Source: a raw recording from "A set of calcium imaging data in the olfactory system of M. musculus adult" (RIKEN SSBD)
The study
The authors use in vivo two-photon GCaMP imaging at several stages of the adult mouse olfactory system, comparing activity during nasal airflow and during odors at several dilutions.

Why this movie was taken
It is one trial of a concentration series that also includes other Hex dilutions, butyric acid and a no-odor blank. The mouse is tracheotomized, with artificial sniffing at one cycle per 0.6 s (inferred). GCaMP3 is in mitral/tufted cells of the olfactory bulb; the signal is thought to be from their dendrites in glomeruli (inferred). Odor: 'Hex' (hexanoic acid or hexanal) 1:2700, read from the file label. Odor onset is not recorded; about 55 s is an estimate from sampled trials of the series. Both panels show the same 509 x 24 µm strip (about 0.66 µm per displayed pixel). Top: fluorescence, gray. Bottom: dF/F against the mean of 48-53 s, blurred: black no change, red +30%, yellow +80%, white +150% or more, blue -25%, cyan -50%. 207 frames, 0.106 s apart, each the mean of 3 scans, from 48.0 to 69.8 s of a 73 s recording. No motion or bleaching correction; detector offset not subtracted.

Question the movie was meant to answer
Does fluorescence along the strip change around the estimated odor time, and if so where, in which direction, when and for how long?

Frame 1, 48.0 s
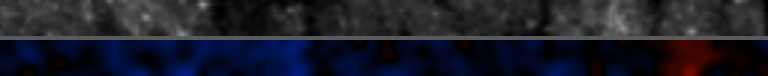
Mitral and tufted cells, the output neurons of the olfactory bulb, each send an apical dendrite into a glomerulus, where it branches into a tuft and receives glutamate from olfactory sensory neurons expressing one receptor type. Depolarization lets calcium into the tuft, and GCaMP3 brightens; periglomerular and short-axon cells restrain this excitation within and between glomeruli. The mottled neuropil, with brighter patches separated by dimmer gaps, fits several dendritic tufts crossed by one narrow strip; the gaps are probably glomerular borders, juxtaglomerular cell bodies or vessels.

Because the trachea is cannulated, the pump rather than breathing draws air over the epithelium, about every 0.6 s. Airflow alone can excite some sensory neurons in other work, so the test is whether dilute Hex adds to, or suppresses, that background, and in which glomeruli.

The bulb is now in its pre-odor state, about 7 s before the estimated onset. Most dendrites sit at or slightly below their 48–53 s mean, while one patch beyond the brightest neuropil is only about 5-10% above it. This is perhaps a spontaneous or airflow-driven calcium rise in one glomerulus, but a single frame cannot separate that from slow drift or noise; repetition at the sniff period would favor airflow.

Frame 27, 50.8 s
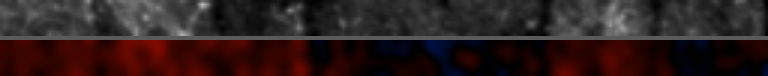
The mitral/tufted tufts are rising and falling together within separate patches, once per pump stroke, probably because each artificial sniff drives mechanosensitive or weakly odor-activated sensory neurons. GCaMP3 in the tufts on one side of the strip, and around the brightest neuropil, sits about 5-10% above the mean at 48.4, 49.0 and 50.8 s, all near the same phase of a 0.6 s cycle, and dips by a similar amount between those peaks. The patch beyond the brightest neuropil cycles more weakly and peaks about 0.1 s later, so its small rise at 48.0 s fits the same rhythm shifted in time rather than noise or drift.

The edges of the modulated zones often match dark gaps in the neuropil, as expected if each glomerulus has its own airflow sensitivity and timing. The middle stretch fluctuates only weakly. In-plane tissue displacement at the sniff rate is below about 0.03 µm and does not track the fluorescence, so sideways movement is an unlikely source; movement in depth is not tested. No sustained change has appeared before the estimated odor time, so a Hex response must stand out from this oscillation.

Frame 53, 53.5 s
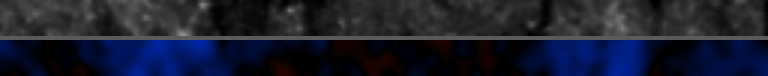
The mitral/tufted tufts are still cycling with the pump, so the decrease at 53.5 s is probably the trough of a sniff cycle rather than odor suppression. GCaMP3 on one side of the strip and in the brightest neuropil is up at 52.6 s, three cycles after 50.8 s, and down at both 51.7 and 53.5 s, also three cycles apart. The swings, about 10-15% from trough to peak in these zones, repeat on every cycle, which makes phase-locking to the pump secure.

The glomerular zones do not cycle in unison. At 52.1 s the brightest neuropil and the patch beyond it are slightly up while the flank is already down; at 52.6 s that patch is slightly down while the others are up. The flank leads, the brightest neuropil follows by somewhat under 0.1 s, and the patch beyond it by about 0.1 s or a little more. Different airflow sensitivity, sensory-neuron latency or local inhibition could stagger the calcium signals. Reversals within 0.3 s are within reach of GCaMP3, which releases calcium with a half-time near 0.13 s at 37 °C in vitro (PMC4630588). The middle stretch remains weakly modulated, and no sustained change has appeared.

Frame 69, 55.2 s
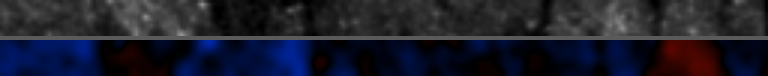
The mitral/tufted tufts are still following the pump, and the first candidate departure from that rhythm appears at 55.2 s, close to the estimated odor time. GCaMP3 in the flank is up at 53.8, 54.3 and 54.9 s and down at 53.5, 54.0 and 54.7 s, close to one cycle per 0.6 s. At 54.3 s the rise extends weakly into the middle stretch. The repeated staggered timing across zones fits airflow-driven input, with each glomerulus holding its own phase.

At 55.2 s the outer flank is low again, as its cycle predicts, but the neighbouring bright patch is near its mean when it should be falling, and the tuft beyond the brightest neuropil holds at about +9%. The tuft had already reached that height at its last two sniff peaks, 54.5 and 55.1 s, so the size of the rise is ordinary; what is unusual is that it does not decline. The raised signal is confined between dark gaps, as expected for one glomerulus. Hex-driven sensory input could be starting, but the departure is barely beyond ordinary cycling. A response would need to persist or grow over later sniffs.

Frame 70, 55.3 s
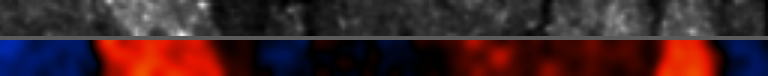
Mitral/tufted tufts in at least two separate glomerular zones are now strongly recruited, probably because Hex has reached the epithelium and their sensory neurons are releasing glutamate together. Within about 0.1 s, GCaMP3 in the bright patch beside the outer flank climbs from near its mean to about 30% above it. The tuft beyond the brightest neuropil goes from about +9% to +35%, so its failure to decline at 55.2 s now looks like an early response.

Both rises are several times the earlier sniff-linked swings, brighten the neuropil itself and stop near dark gaps. The outer flank stays below its mean, which argues against movement or a general brightness change and fits receptor-specific input. The brightest neuropil and part of the middle stretch rise weakly, by about 10%, perhaps from weaker or later Hex input. The low flank need not be inhibited, since it dipped similarly before. Persistence over later sniffs remains the test.

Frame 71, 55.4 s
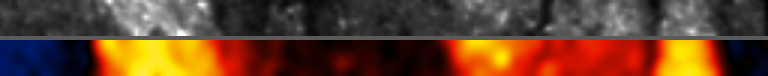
The Hex response is growing and spreading to more glomeruli within a single sniff, probably because sensory-neuron input is still building across the epithelium. In about 0.1 s, mitral/tufted GCaMP3 in the two zones recruited first at least doubles its rise, to about 70-75% above the mean. A third zone, the part of the middle stretch that had risen weakly, now reaches about +50%, and the originally brightest neuropil, across a dark gap from it, reaches only about +25%.

This graded pattern fits receptors with different Hex sensitivity. The third zone began rising in the same frame as the others but runs about one frame behind, which could mean slower sensory-neuron recruitment, or simply a weaker initial input.

The outer flank stays below its mean, though less so, while the opposite edge returns near baseline and the rest of the middle stretch lifts slightly. Their small changes could be weak input, sniff cycling or out-of-focus fluorescence, so lateral inhibition is not shown.

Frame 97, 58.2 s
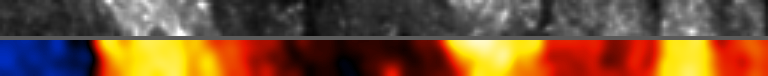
The Hex response has persisted across several sniffs, probably because sensory neurons keep releasing glutamate onto the same mitral/tufted tufts, which rules out a chance swing. The third zone, last of the main three to rise, has the strongest core, at or above +150% from about 55.7 s; averaged over each zone, all three peak together near +130% at 56.0-56.1 s. The opposite edge climbs from baseline to about +45%, so it holds a late-recruited tuft rather than mere cycling, as I had allowed. Most of the middle stretch stays within about 10% of baseline. Each pump stroke still modulates the response, and its swing in the bright patch has grown beyond the pre-odor one.

By 58.2 s all active zones have eased compared with 56.4 s, at nominally the same sniff phase: the three strong zones by roughly 10-25%, the originally brightest neuropil by about 40%. Receptor adaptation or presynaptic and local inhibition could cause this.

The outer flank stays about 8-16% below its mean even at its sniff peaks, and its own sniff swing shrinks to about half. This now favors real suppression, through lateral inhibition or reduced sensory input.

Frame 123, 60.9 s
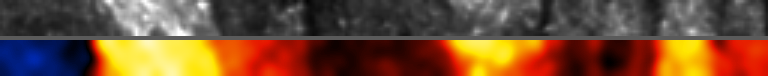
Hex keeps driving the responsive mitral/tufted tufts, but their outputs now decline at different rates, probably because adaptation and presynaptic or local inhibition differ between glomeruli. GCaMP3 in the bright patch beside the outer flank swings with each pump stroke, rebounding to about +115% at 59.1 s, dipping to about +73% at 60.0 s and recovering to about +100% by 60.9 s. Its dimmer neighbour toward the middle follows, peaking near +40% at 59.1 s. The lows at 58.2 and 60.0 s and the highs at 59.1 and 60.9 s are each three cycles apart, so the pump still paces odor input. Much of this patch's low at 58.2 s was therefore a sniff trough, laid over a slow loss in its peaks from about +127% at first.

The third zone and the tuft beyond the originally brightest neuropil decline faster: between the matching phases 59.1 and 60.9 s the third falls from about +88% to +66%, the tuft from about +92% to +70%. The originally brightest neuropil drops to about +10%, close to baseline. The outer flank stays about 9-17% below its mean throughout, strengthening the case for sustained suppression without identifying its circuit.

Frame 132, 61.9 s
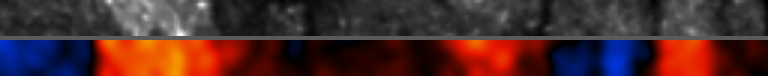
The Hex response is now weakening across all the active glomeruli while the pump still modulates it, probably because odor input to the sensory neurons is falling, through the end of the odor pulse, adaptation or presynaptic inhibition. Mitral/tufted GCaMP3 in the bright patch beside the outer flank dips to about +65% at 61.2 s, rebounds to about +95% at 61.4 s, then drops to about +45% by 61.9 s, although it was already climbing at about that phase one cycle earlier. The third zone and the tuft past the originally brightest neuropil bottom slightly later, near 61.3 s, recover only to about +45% and +58%, and end near +24% and +35%; the opposite edge nears baseline.

The originally brightest neuropil drops about 10% below its mean at 61.9 s, having only touched it at 61.3 s, perhaps through inhibition outlasting its weak excitation. The outer flank begins to recover at the same moment: its trough at 61.3 s is only about -5%, it returns to its mean at 61.5 s, then dips to about -10% with the next sniff trough. Suppression had held through every earlier sniff peak of the response, so its release tracks the loss of excitation next door. The next sniffs will show whether Hex drive has ended.

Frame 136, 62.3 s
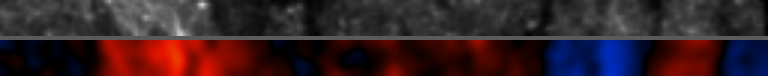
The Hex drive has probably ended, so calcium is draining from the mitral/tufted tufts without a full new sniff response to refill them. The bright patch beside the outer flank reached about +95% at 61.4 s, but one cycle later, at 62.0-62.1 s, it holds only about +40%, then falls to about +24%. The third zone and the tuft past the originally brightest neuropil fall to about +5% and +13% over 0.4 s, a pace compatible with GCaMP3 decay.

The pump probably still runs: the outer flank climbs slightly above its mean at 62.1-62.2 s, then returns to it, while the middle stretch rises weakly and briefly. Loss of odor rebounds with airflow cycling preserved favors odor clearance over adaptation alone. The flank's recovery also links its earlier suppression to Hex.

The originally brightest neuropil stays about 10% below its mean, more in its core, and the opposite edge now joins it at about -7%, perhaps through lingering inhibition or reduced sensory release.

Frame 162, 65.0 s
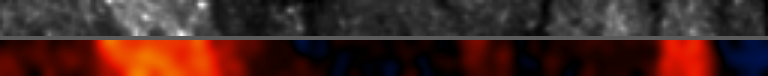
Mitral/tufted tufts in the two zones recruited first are regaining excitation, sniff by sniff, after the Hex response collapsed. GCaMP3 in the bright patch beside the outer flank bottoms near +3% at 63.0 s, then its sniff peaks climb from about +25% at 63.3 s to +35-42% by 63.9-65.0 s. The tuft past the originally brightest neuropil bottoms earlier, at about +5% near 62.5 and 63.1 s, and its peaks regain about +30-35%. Because the peaks grow over several cycles, phase alone does not explain the climb.

The third zone, with the strongest core during Hex, stays near baseline with only a weak late rise, which argues against a full return of the odor pulse. Residual Hex driving the most sensitive glomeruli, or airflow input amplified as adaptation and inhibition lift, could explain the selectivity.

The originally brightest neuropil undershoots to about -19% at 62.5 s, then resumes cycling around its mean from about 63.3 s. The outer flank is mostly slightly raised, reaching about +10-14% at sniff peaks. The opposite edge remains about 5-10% low, easing only late.

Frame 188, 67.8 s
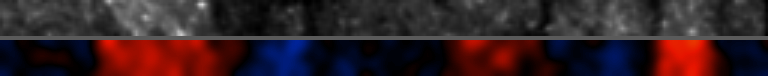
The mitral/tufted tufts have settled into a sniff-modulated afterphase, with the main Hex-responsive glomeruli still above their pre-odor mean, probably through residual Hex or enhanced airflow drive. GCaMP3 in the bright patch beside the outer flank rises and falls on every pump cycle, between troughs near +15-20% and peaks near +45-50% at 65.7, 66.3, 66.9 and 67.5 s. The tuft past the originally brightest neuropil swings almost as much, between about +16% and +45%. Before odor the same zones swung by only about 14% and 8% from trough to peak, so each sniff now carries a larger calcium transient on a raised floor. In the bright patch the peaks have nearly stopped growing.

The third zone also regains sniff-locked rises, but small ones, between about baseline and +19%, so the selectivity I inferred for the first two zones was partly a delay.

The outer flank and originally brightest neuropil mostly cycle around or slightly above their means. The part of the middle stretch nearest the bright patch dips by roughly 10% in sniff troughs, but recovers between them, so lasting inhibition is not shown.

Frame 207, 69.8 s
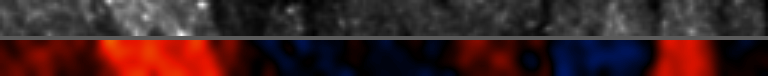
Sniff-by-sniff input still drives the mitral/tufted tufts, and the two zones recruited first remain above their pre-odor mean at the end of the movie, probably through residual Hex or lasting sensitization to airflow. GCaMP3 in the bright patch beside the outer flank swings from troughs of about +13-22% to peaks of about +48% at 68.1 s, +44% at 68.7 s and +42% at 69.3 s, one pump cycle apart. The tuft past the originally brightest neuropil peaks near +43-48% on the same cycles. Neither zone's mean is still rising clearly, so the recovery has reached a plateau.

The third zone oscillates weakly above its mean, between about +3% and +18%. At 69.5 s the bright patch has already fallen halfway while the tuft is only starting to decline, so glomerular timing still differs by somewhat less than 0.1 s. The originally brightest neuropil dips to about -11% at 69.7 s, an ordinary sniff trough.

The main Hex response therefore ran from about 55.2 to 62.2 s. Its afterphase is unresolved at 69.8 s. In-plane displacement stays near 0.1 µm or less and several zones sit at baseline, which makes general drift an unlikely cause, although a change in depth cannot be excluded.

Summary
Mitral and tufted cells receive sensory-neuron glutamate in glomerular dendritic tufts, where GCaMP3 reports the resulting calcium rise; local interneurons can restrain it. From 48.0 to about 55 s, tufts cycled by 5-10% around their means every 0.6 s, probably with pumped airflow; zones peaked up to about 0.1 s apart, and in-plane movement was too small to explain this. From 55.2-55.4 s, separate zones rose abruptly: first the bright patch beside the outer flank and the tuft beyond the brightest resting neuropil, then a third zone in the middle stretch. All three peaked near +130% at 56.0-56.1 s, the third with the strongest core. The opposite edge joined later, to about +45%, and much of the middle stretch barely responded. The outer flank fell 8-17% below its mean. Activity persisted over about ten sniffs, still modulated by the pump, and declined faster in the third zone and tuft than in the bright patch. It collapsed between 61.3 and 62.3 s, as the flank recovered. The brightest resting neuropil, only moderately excited, undershot to about -19% at 62.5 s, then recovered. From about 63 s the first two zones regained calcium as enlarged sniff-locked transients that had levelled off, still raised, by 69.8 s.

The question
Yes: fluorescence changes near the estimated odor time, clearly and with glomerulus-like patchiness. Two zones begin rising at 55.2-55.3 s and a third runs about one frame behind; the main increase lasts about 7 s, to 62.2 s. Frames at 58.2 and 62.3 s show its persistence and collapse. The outer flank decreases by about 10-15% over the same period and recovers from 61.3-62.2 s. A smaller increase, about +30% on average, persists in the first two zones to the end.

A no-odor trial of the same strip lacks the large responses, so most of the change can be assigned to Hex. That blank is not silent, however: between about 55.6 and 61 s the bright patch averages +16%, with peaks to +35%, and the brightest resting neuropil falls about 11%, perhaps from a flow change or trace odor. Exact odor onset remains unrecorded, and the late phase's duration is unresolved.

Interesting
1. The third zone lagged by about one frame yet had the strongest core, so recruitment order did not predict strength. It also starts smaller than the bright patch in single trials at 1:300 and 1:8100. The brightest resting neuropil responds more to weaker Hex (about +60% at 1:8100, +23% here, +8% at 1:300), as in the non-monotonic mitral/tufted glomeruli reported in awake mice (PMC11908152). Stronger local inhibition at higher concentration could explain this, but with one trial per dilution, trial order is not excluded. Repeated, shuffled trials with sensory-terminal imaging would test it.

2. The outer flank stayed low while its neighbour was excited, its own sniff swing halved, and it recovered as the main response ended. The same decrease and smaller swing recur at 1:300 and 1:8100 but not in the blank, and butyric acid excites this flank strongly, so it holds responsive tufts. Suppression by Hex is fairly sure; lateral inhibition or reduced airflow-driven sensory input could cause it. Sensory-terminal imaging and local GABA-receptor block could separate these.

3. After the collapse, sniff-locked swings in the bright patch were over twice, and in the tuft over three times, their pre-odor size, on a raised mean. The bright patch does the same at 1:300 and 1:8100 and stays flat in the blank, so drift is an unlikely cause. Residual Hex or altered airflow sensitivity could explain it; confidence in either is low. Longer recordings with a photoionization detector and airflow pauses would help.

